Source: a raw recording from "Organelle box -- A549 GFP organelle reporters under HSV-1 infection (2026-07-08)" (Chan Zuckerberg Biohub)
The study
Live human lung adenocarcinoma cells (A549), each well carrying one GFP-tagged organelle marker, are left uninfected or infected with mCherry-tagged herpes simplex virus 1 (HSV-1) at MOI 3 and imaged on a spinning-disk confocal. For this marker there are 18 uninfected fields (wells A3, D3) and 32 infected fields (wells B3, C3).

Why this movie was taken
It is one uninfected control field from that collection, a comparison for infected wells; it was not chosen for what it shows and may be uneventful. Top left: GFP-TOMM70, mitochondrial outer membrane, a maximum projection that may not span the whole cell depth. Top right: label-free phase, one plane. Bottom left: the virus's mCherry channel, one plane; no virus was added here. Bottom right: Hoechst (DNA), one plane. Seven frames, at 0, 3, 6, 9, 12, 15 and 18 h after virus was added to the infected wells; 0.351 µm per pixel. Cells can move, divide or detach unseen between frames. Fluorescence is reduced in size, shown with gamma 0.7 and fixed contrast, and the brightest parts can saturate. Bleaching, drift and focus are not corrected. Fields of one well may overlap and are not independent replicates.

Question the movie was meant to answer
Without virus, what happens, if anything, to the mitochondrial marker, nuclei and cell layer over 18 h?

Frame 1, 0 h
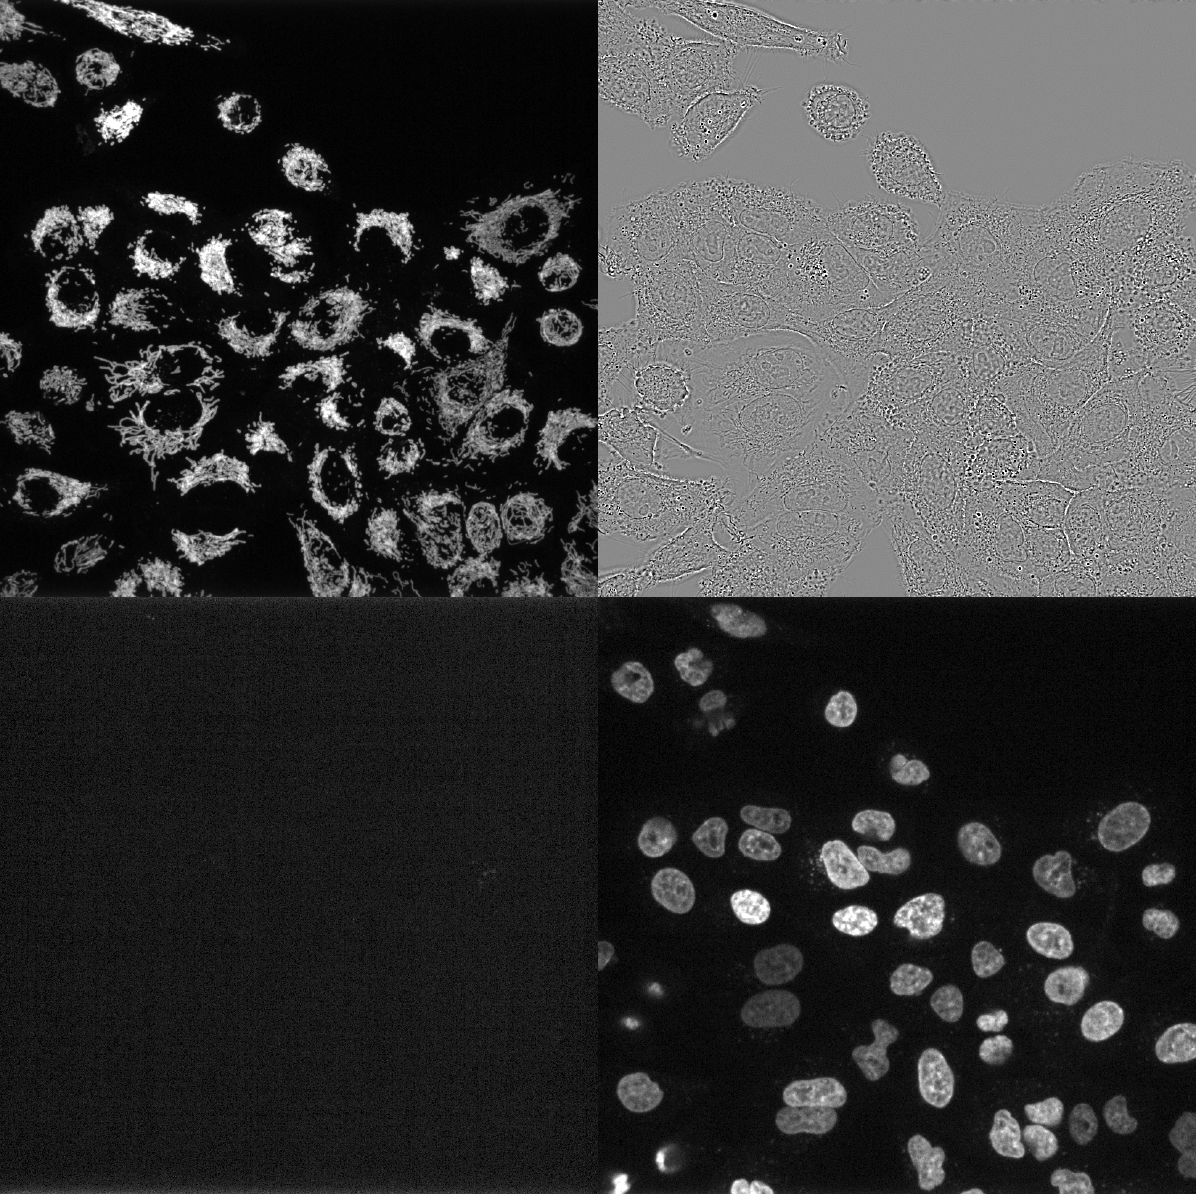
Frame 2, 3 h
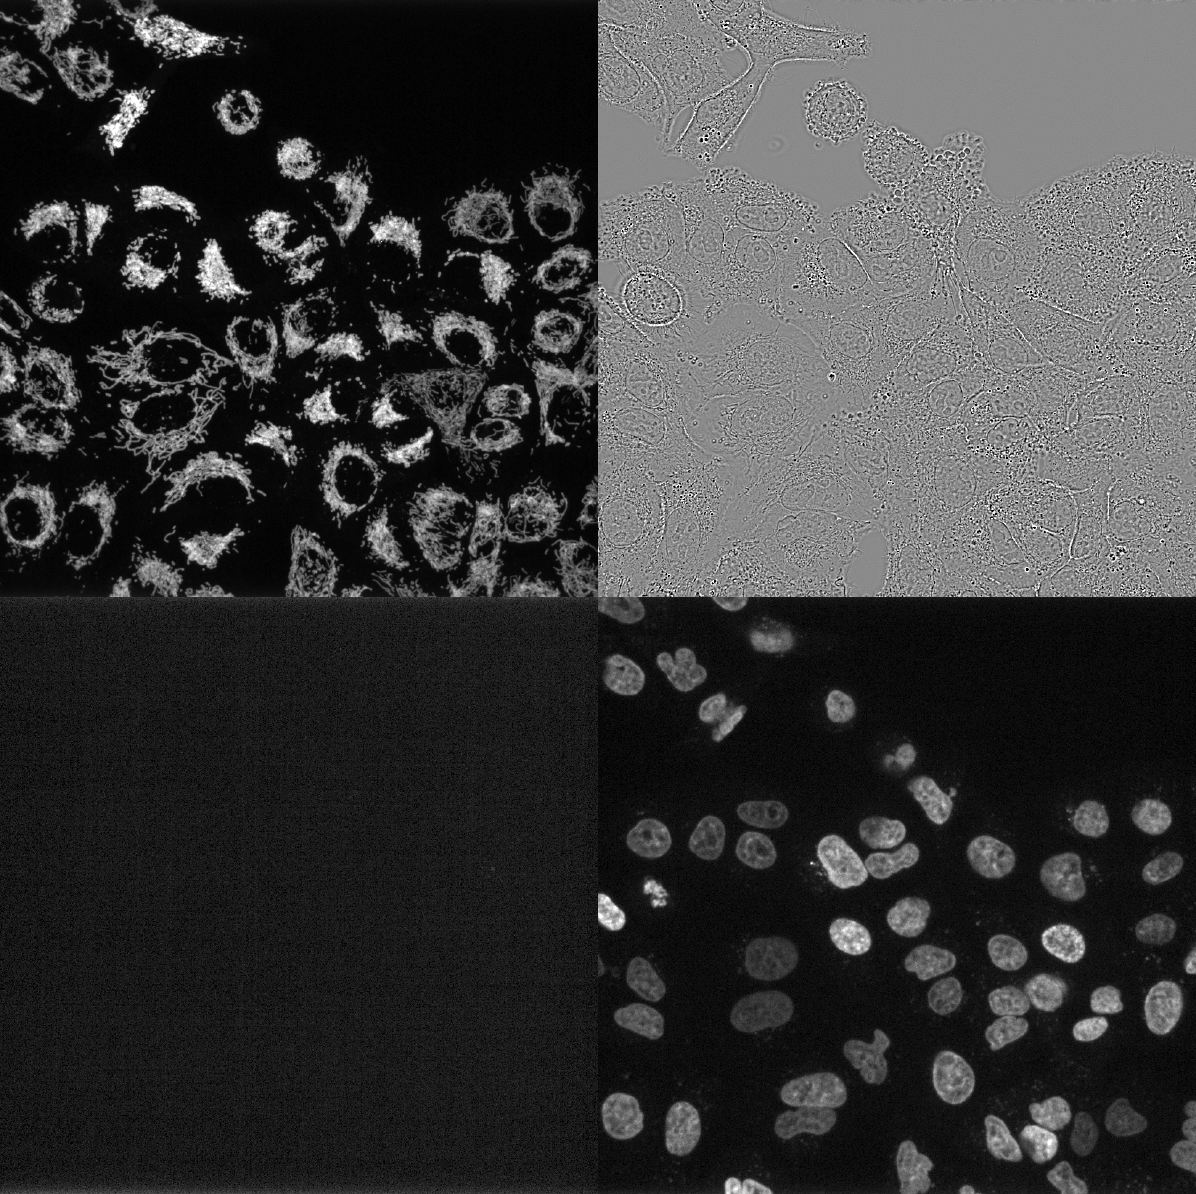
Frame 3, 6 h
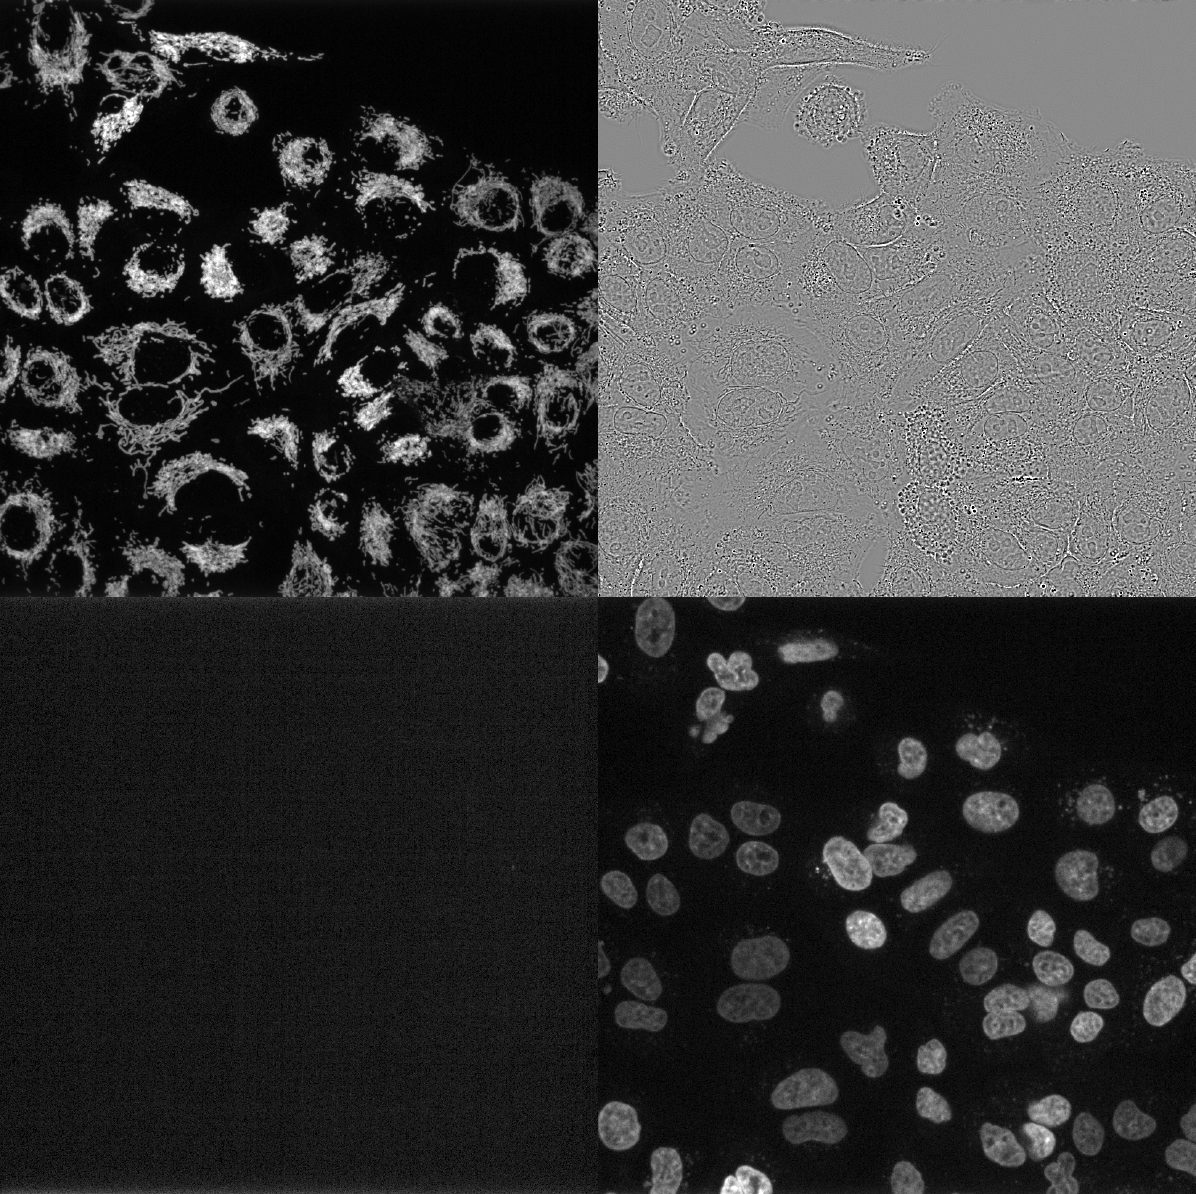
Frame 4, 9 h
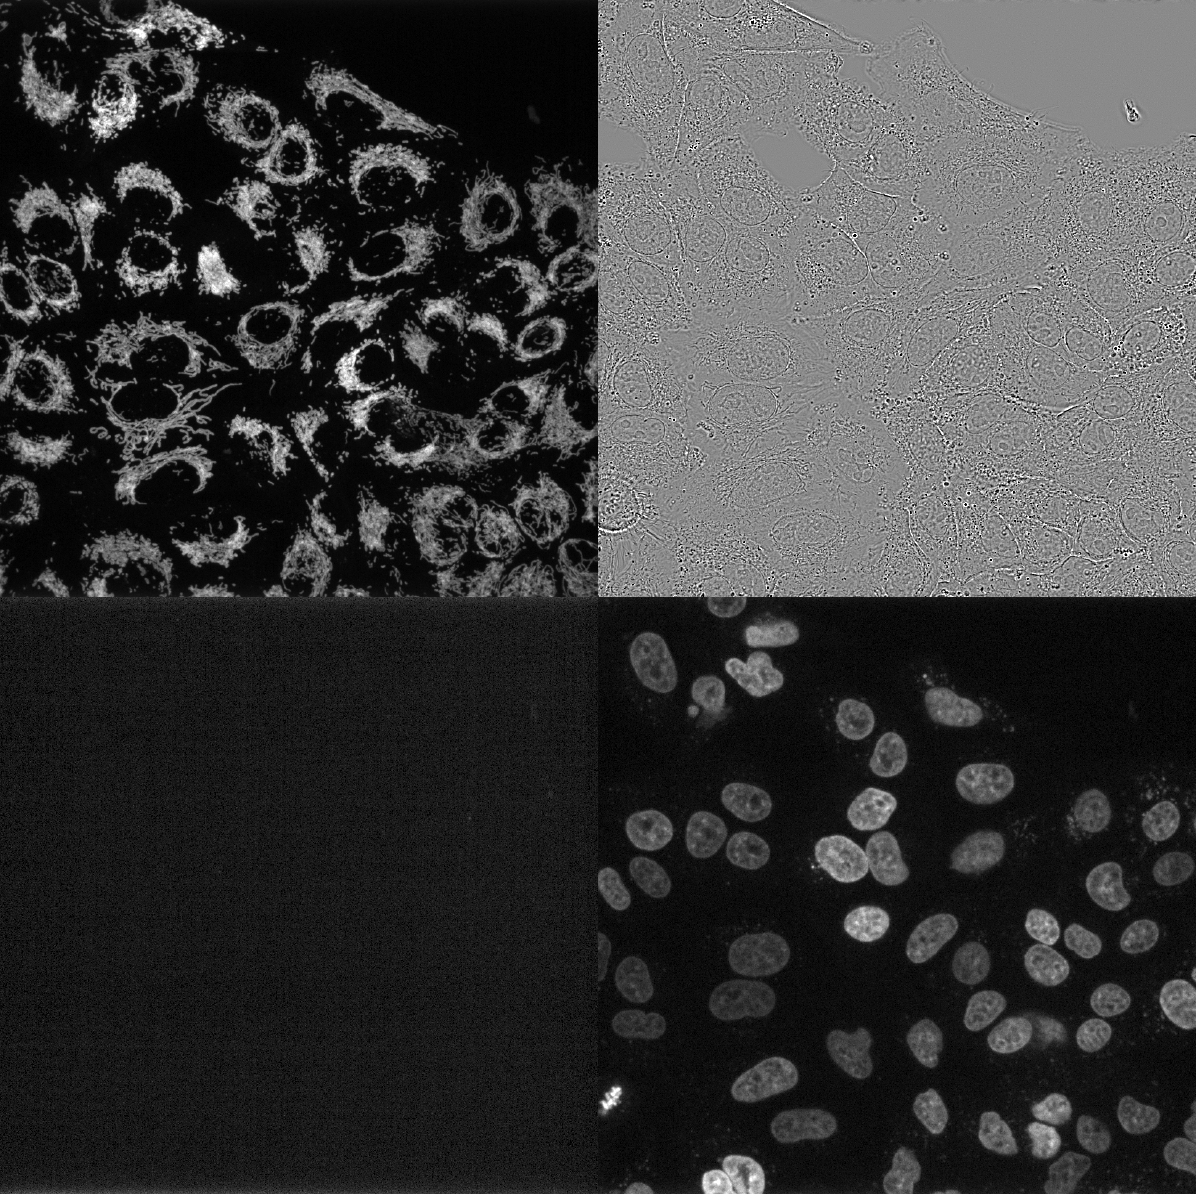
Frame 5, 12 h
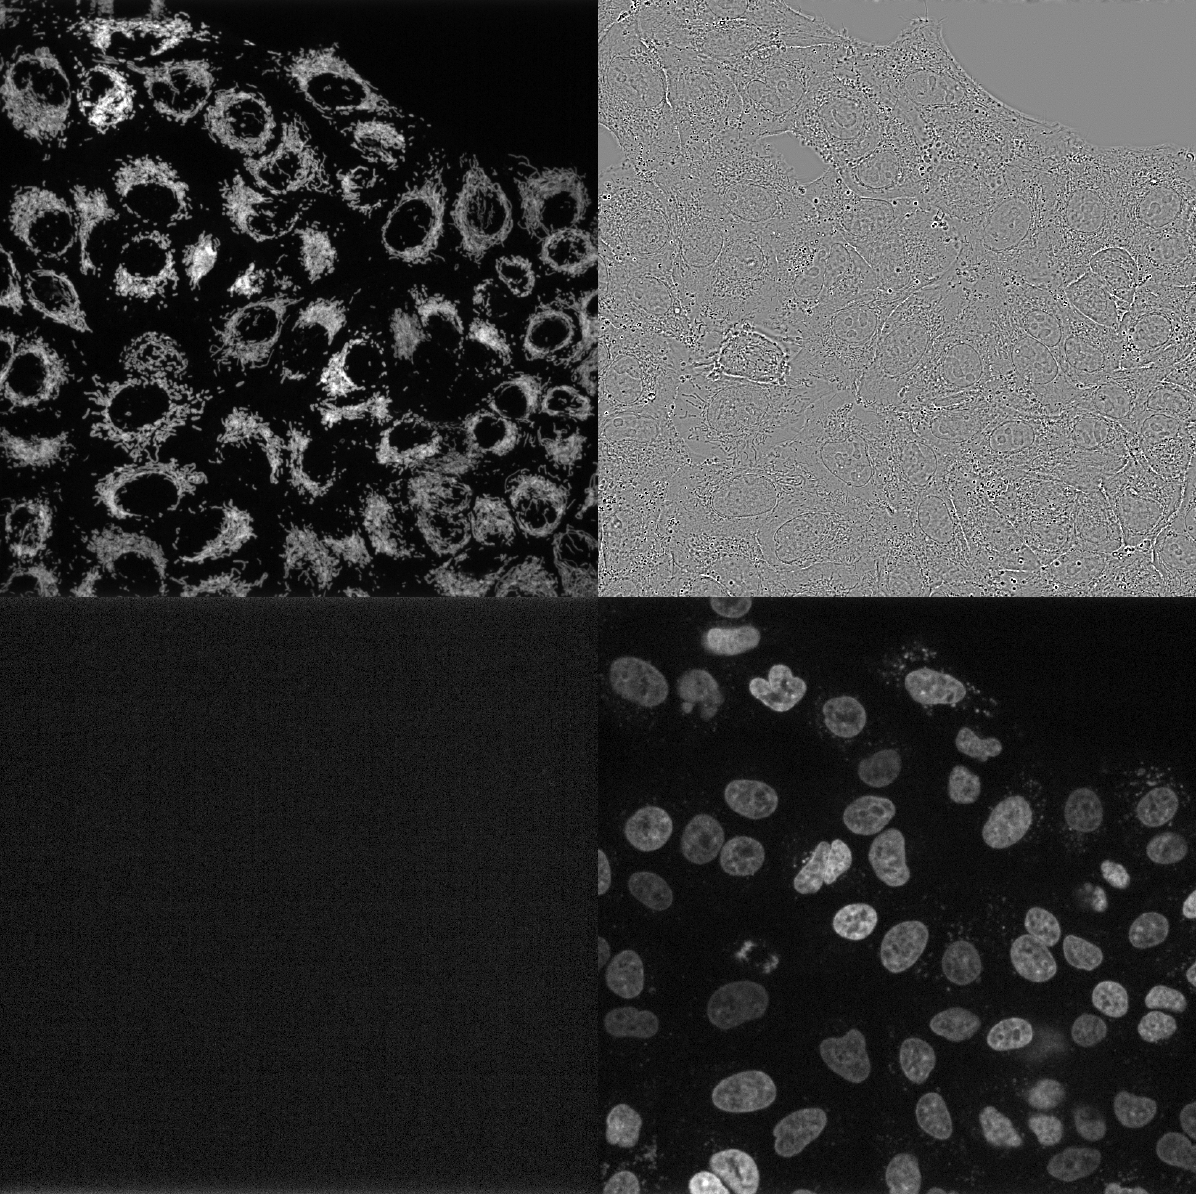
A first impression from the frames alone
A dim-Hoechst, long-tubule state is shared by two neighbours and passed to all four descendants. Seen: two adjacent flat cells have large nuclei that are clearly dimmer than those around them (about 40% of typical intensity at 0 h in the earlier analysis). They also carry the longest branched mitochondria in the field. Both divide between 9 and 15 h, and the four descendants still have dim nuclei and partly tubular networks at 18 h. Known: some A549 cells exclude Hoechst through ABCG2 (side population, PMC6000669). Inference: the pair may be sisters with a heritable state that links dye efflux or nuclear thinness to a fused mitochondrial network. The persistence through mitosis is the unusual part, because a purely cell-cycle-dependent dimness should reset in the daughters. There is only one lineage, Hoechst is a single plane, and flat spreading alone could make nuclei dim and tubules easy to resolve.

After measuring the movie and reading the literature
Dim nuclear dye persists; tubule link unsupported
Two neighbouring cancer cells with unusually faint DNA dye have four daughters that are also faint, but keeping roughly the mother's dye level was common (11 of 14 other checked divisions), and other faint cells did not on average have longer mitochondria, so nothing beyond this one pair supports a link between the two traits.

What could not be tested comes first. There is no efflux assay, inhibitor, Hoechst z-stack or H2B label, so the cause of the dimness is unknown. Only one lineage shows both traits in full.

The observation is real. Two adjacent large nuclei start at about a third of the field's typical Hoechst level and stay among the three dimmest; at 15 and 18 h all 4 of 4 descendants are below every other measured nucleus. Both cells divide between 9 and 15 h. Their mitochondrial networks rank at the 93rd-100th percentile for connected size before division; the descendants range from the middle to the top.

The reader thought persistence through division unusual. In these fields relative nuclear brightness is generally kept: r = 0.90 over 3 h and 0.74 over 12 h outside the pair, against 0.31 between neighbours, and in 11 of 14 other checked divisions both daughters stay within 0.5 log2 of the mother. Two qualifications matter. None of those 14 mothers is below half the median, and dim nuclei do drift back: 7 of 17 are still below half after 12 h. So the pair is a strong example, not a typical one. By eye, dim cells in D_3_6 and A_3_2 also have dim daughters.

The tubule link finds no general support. Over 417 tracks outside the pair, dimness and length per free end correlate at -0.06 (95% CI -0.16 to 0.04), and dimness and network size at 0.00. The 26 dim tracks lean slightly toward tubular (median percentile 56 against 47, p = 0.11), too few to exclude a rare subset. D_3_6's dim pair begins with compact mitochondria, at percentiles 4 and 19; A_3_2's very dim cell becomes tubular by 6-12 h.

Imaging could have made part of this. Hoechst is one plane, so a flat nucleus can look dim; GFP is a maximum projection, so crossing tubules merge into one network and a spread cell resolves better than a rounded one. The anaphase of the upper cell is dimmer than three other mitoses in the movie, which argues for less dye per DNA, but it is one event in one plane and another movie has one equally dim. Averaging and excerpting are not involved: values are per nucleus, at every frame. The 3 h interval leaves daughter links to position.

The closest paper opened, PMC5113006, reports low-Hoechst, ABCG2-linked A549 cells whose state is not permanent. What remains new is only watching dye level being kept through division. The record has no paper and does not mention it.

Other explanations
1. Thin nuclei in one confocal plane. For: large nuclei, spread cells. Against: area barely predicts intensity among other nuclei (r -0.18 to 0.27); daughters are small yet still dim; the lineage's anaphase plates are 0.27 and 0.18 against 0.65, 0.91, 0.58 in the other three mitoses of this movie. Counter-evidence: across movies one other mitosis is as dim (0.215, A_3_0 at 18 h), one plate here is probably out of focus, and dye falls with time; scaled to the field median the plates (1.57, 1.01) are still the lowest of the correctly placed windows (others 1.68-6.46), but 1.68 is close. Not excluded; sole cause about 20%.
2. Dye dilution or washout. For: median intensity fell from 0.267 to 0.126 over 18 h, fastest in the first 3 h. Against: median shift of relative brightness at checked divisions is -0.07 log2 outside the pair (range -0.59 to 0.53). Dye protocol not recorded. About 25%.
3. ABCG2-type efflux. For: A549 has such cells in print. Untested here. About 40%; can combine with 1 and 2.
4. A heritable state that couples low dye to fused mitochondria. For: this lineage; in A_3_2 the very dim cell ranks 75th-100th percentile for length per end at 6-12 h (28th at 0 h). Against: no correlation over 417 tracks; D_3_6's dim pair starts at percentiles 4 and 19. About 5%.
5. Display, saturation or focus artefact for the dim pair. Against: sharp-edged, unsaturated, beside bright nuclei in every frame. Under 3%.

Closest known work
Nearest, PMC5113006 (opened, passages): A549 Hoechst staining and ABCG2 by flow cytometry and modelling. Same: A549 contains low-Hoechst cells, about 2-20% depending on culture time, on a continuum with transporter number and cell-cycle stage; sorted single cells regenerate both classes, so the state changes over weeks. Differs: no lineages followed in time-lapse, no mitochondrial shape found in the passages read (a search for 'mitochond' returned none). Left as new: only a direct view of dye level being largely kept over 3-18 h and through divisions.
PMC6000669 (opened): 5.93% side population in A549, 0.32% with verapamil; no lineages or mitochondria.
PMC11468280 (opened, passages only): live imaging with Hoechst 33342; searches for daughter, division and dilution returned nothing.
Abstract only: PMC6418128, sister ES cells correlate in transcription; PMC4441460, hyperfusion at G1-S and fragmentation into mitosis; PMC7993880, swollen mitochondria in A549.

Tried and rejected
Mean branch length missed the visibly tubular upper cell at 0 h, so network size and length per free end were used. These were chosen after seeing that failure. Frame-level statistics (1,039 cell-frames) repeat the same cells; the track-level test replaces them. Of 30 automatic divisions 15 were kept by eye; the selection is subjective, one kept case (no. 11) may have an out-of-focus daughter and one omitted case (no. 14) looks real; swapping these gives r = 0.93. One mitosis window in D_3_6 was misplaced on empty ground (0.022) and is ignored. First coordinates for D_3_6 were wrong and corrected; the faintest 18 h nuclei in D_3_6 and A_3_2 were not segmented, which loses the dimmest cells. Whether the pair are sisters cannot be tested: they are two cells at 0 h.

